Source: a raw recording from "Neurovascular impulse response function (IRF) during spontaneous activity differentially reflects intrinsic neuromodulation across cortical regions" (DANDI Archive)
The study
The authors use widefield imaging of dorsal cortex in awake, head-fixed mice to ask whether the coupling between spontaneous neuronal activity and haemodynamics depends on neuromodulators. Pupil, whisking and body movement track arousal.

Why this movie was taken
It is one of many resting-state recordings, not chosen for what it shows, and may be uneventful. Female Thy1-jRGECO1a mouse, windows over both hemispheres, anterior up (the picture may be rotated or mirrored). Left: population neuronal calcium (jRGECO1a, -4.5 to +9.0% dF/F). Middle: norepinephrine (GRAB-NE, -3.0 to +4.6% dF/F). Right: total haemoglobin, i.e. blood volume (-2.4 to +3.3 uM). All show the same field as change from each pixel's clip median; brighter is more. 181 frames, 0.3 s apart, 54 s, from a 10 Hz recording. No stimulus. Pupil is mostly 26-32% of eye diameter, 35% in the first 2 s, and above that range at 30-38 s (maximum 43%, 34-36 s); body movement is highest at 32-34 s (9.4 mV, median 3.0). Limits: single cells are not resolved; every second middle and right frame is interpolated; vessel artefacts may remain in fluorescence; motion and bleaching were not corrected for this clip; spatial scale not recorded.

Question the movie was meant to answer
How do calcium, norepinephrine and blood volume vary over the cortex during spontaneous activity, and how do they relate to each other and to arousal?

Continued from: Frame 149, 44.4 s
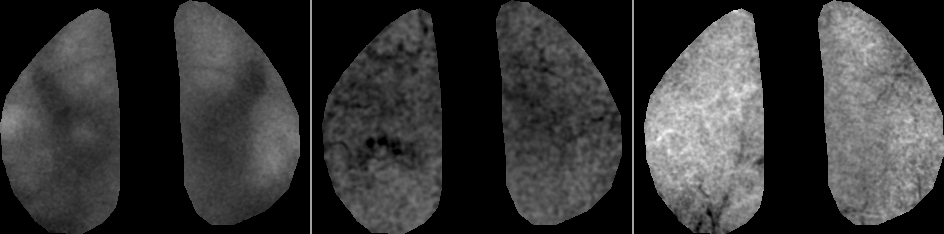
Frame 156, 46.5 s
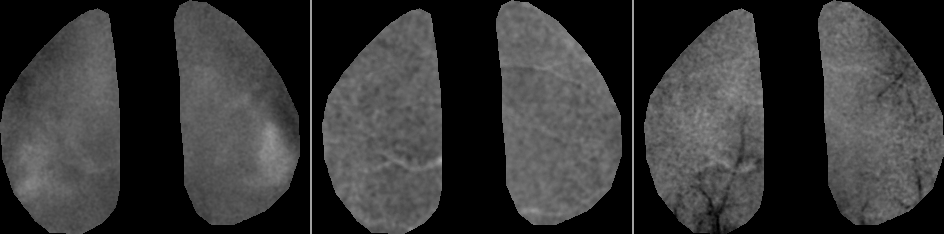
Pyramidal activity jumps from the lateral margins to central-medial and posterior cortex, and a second, briefer but larger filling follows. Calcium spreads across that territory in both hemispheres at 44.7 s and peaks at 45.0 s with paired anterolateral foci, while the margins become troughs. By 45.6 s the medial activity has largely gone, though one hemisphere keeps an anterolateral focus to 45.9 s. Posterolateral activity appears by 46.5 s, stronger in the opposite hemisphere.

Haemoglobin drops at 45.0 s as the lateral artery fades, then rises by 45.6 s, above its 44.4 s level, most clearly in central-medial tissue, under a second after the burst began. This supports local coupling; body movement above its median at 44–46 s may add a shared dilation. Tissue then drains by 46.5 s; lateral and posterior vessels darken, probably as arteries recoil and downstream vessels empty.

GRAB-NE climbs back from its 44.4 s low and stays close to its median through the second filling, with only a local medial dip in one hemisphere. Absorption therefore does not dominate here, unlike at 44.4 s, and the pupil gives no evidence of arousal. A posterior line turns from dark to bright while haemoglobin there stays relatively high, favouring oxygenation, imperfect correction or movement over local release.

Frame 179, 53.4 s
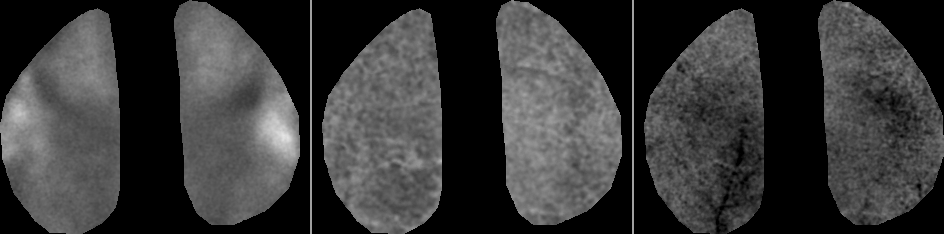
The cortex returns to low-arousal cycling: pyramidal networks alternate between lateral and anterolateral bursts and troughs, while blood volume fills and drains only weakly. Both lateral margins, probably somatosensory, flare at 48.0–48.6 s with paired anterolateral foci, probably sensorimotor, which recur from 49.8 to 51.3 s. One lateral margin flares strongly on its own at 50.7 s. Anterior cortex goes quiet at 52.2 s, and both margins flare again at 53.4 s.

Haemoglobin rises only to about 0.2 µM at 49.8 s and near its median at 52.2 s, with lows at 51.6 and 53.4 s, far smaller than the swings around 22 and 29 s although the lateral bursts are as strong. Body movement is mostly below its median, so weaker shared dilation is a likely reason. The final flare has not yet refilled its tissue, and the anterolateral patch emptiest at 53.4 s in one hemisphere was among the quiet territory at 52.2 s, fitting withdrawal of local dilation. The posterior trunk stays darker than its surroundings throughout while both rise and fall together.

GRAB-NE moves opposite to haemoglobin, as absorption predicts, but its swings of about 1.5% are large for such small blood changes, and dark midline-directed lines at 49.8 s lack matching haemoglobin rises. Oxygenation or movement probably contributes; norepinephrine change remains unproven.

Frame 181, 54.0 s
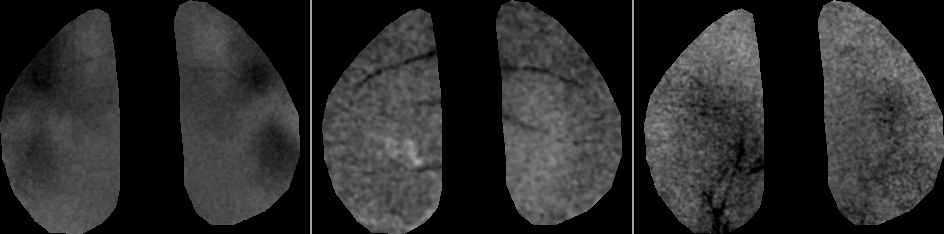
The lateral burst ends in local silence while blood begins refilling parts of the cortex. Pyramidal calcium collapses by 53.7 s at one margin; the other focus shifts slightly posteriorly and outlasts it. By 54.0 s paired anterolateral and lateral troughs remain, probably a synchronized down state after withdrawn excitation or recruited inhibition. The mirrored troughs but unequal endings again suggest loose bilateral coupling.

Haemoglobin gains only about 0.2 µM on average by 54.0 s, but 0.4–0.5 µM in frontal cortex and at both lateral margins, which were active at 53.4 s, while medial and posterior tissue stays low. This supports local coupling at a lag of about 0.6 s. The posterior trunk and its midline branch stay dark, like the posterior tissue around them; delayed filling is possible.

GRAB-NE falls broadly and strongly in frontal and lateral cortex where blood rises, as absorption predicts. It also falls by about 1% in medial cortex of one hemisphere where blood does not change, the midline branch is dark in both signals, and anterior lines darken without matching haemoglobin rises. Oxygenation or movement therefore contributes; a norepinephrine change remains unproven.

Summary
Pyramidal networks in the awake dorsal cortex cycled between brief bursts and shared quiet, in near-mirrored but loosely synchronized areas, probably through callosal or thalamic input. Calcium alternated between lateral, anterolateral and medial cortex (27.6–28.5, 43.2–45.0 s). Once each moment's cortex-wide average is set aside, blood volume followed local calcium by about 0.9–1.2 s, as expected when activity dilates arterioles. The shared part behaved differently: cortex-wide calcium did not lead the large fillings at 5.4, 15.0, 22.2 and 29.4 s at a fixed lag. Outside arousal, average blood volume was higher in the 2 s periods with more body movement (rank correlation about 0.8), so small movements probably drive much of it, as known in awake mice (PMC8802326).

Around 30–38 s the pupil widened and the mouse moved. The cortex first lost blood, then central-medial activity, sustained from 32.4 to 35.4 s, filled its own territory. GRAB-NE rose by 2–3% and declined in steps to near its median by 42.0 s. Low-arousal cycling then resumed with small blood swings until 54.0 s.

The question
Partly. Calcium varies fastest and most regionally, and blood volume follows it locally, most clearly at 18.9–19.8, 32.4–34.8, 39.9–41.4 and 43.2–44.4 s. Filling of quiet tissue (21.6, 29.4 s) shows that local calcium is not enough to predict blood volume.

Norepinephrine is plausible but unproven. The arousal plateau resists explanation by blood volume, since it outlasted local filling. However, a mutant sensor that does not respond to norepinephrine rose about 2% in another mouse of this dataset during movement and pupil widening, with similar midline vessel lines, then fell back. Part or most of the rise here could therefore be movement or haemodynamic signal; with two-photon imaging, plain GFP likewise explains a large fraction of GRAB responses (PMC12119086). At low arousal GRAB-NE tends to oppose haemoglobin, but inconsistently in size. Blood loss at 30.6–31.2 s fits noradrenergic constriction, but recoil after the 29.4 s peak fits too. One episode, combined with movement, cannot show that norepinephrine changes the coupling.

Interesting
1. The hemispheres' blood volumes moved together, but one swung more in most fills and drains (9.6, 15.0, 22.2, 24.0 s; the other's swing was about 0.7 as large). The steady ratio suggests a difference in window, vessel layout or tone rather than event-by-event coupling; at 19.8 s the other side was fuller. I am confident of the ratio and unsure of its cause. Repeat sessions and arteriole diameter imaging would test it.

2. A posterior patch in one hemisphere changed GRAB-NE contrast: bright within a dark rim whenever blood was high (15.0, 22.2, 29.4 s), dim when it was low (16.8, 24.0 s). An outlined patch recurs there in another recording of this mouse. A fixed optical or vascular boundary, perhaps uneven expression, is likelier than a distinct norepinephrine area. A ligand-insensitive sensor in the same mouse and area mapping would settle it.

3. The posterior trunk was fuller than its surroundings from about 10 to 36 s but darker from 38.4 s to the end. Arousal may leave a lasting change in vessel filling, but slow drift is possible, and the trunk was also slightly dark at times before 10 s. Confidence is low to moderate. Angiography and averaging over many arousals would test it.

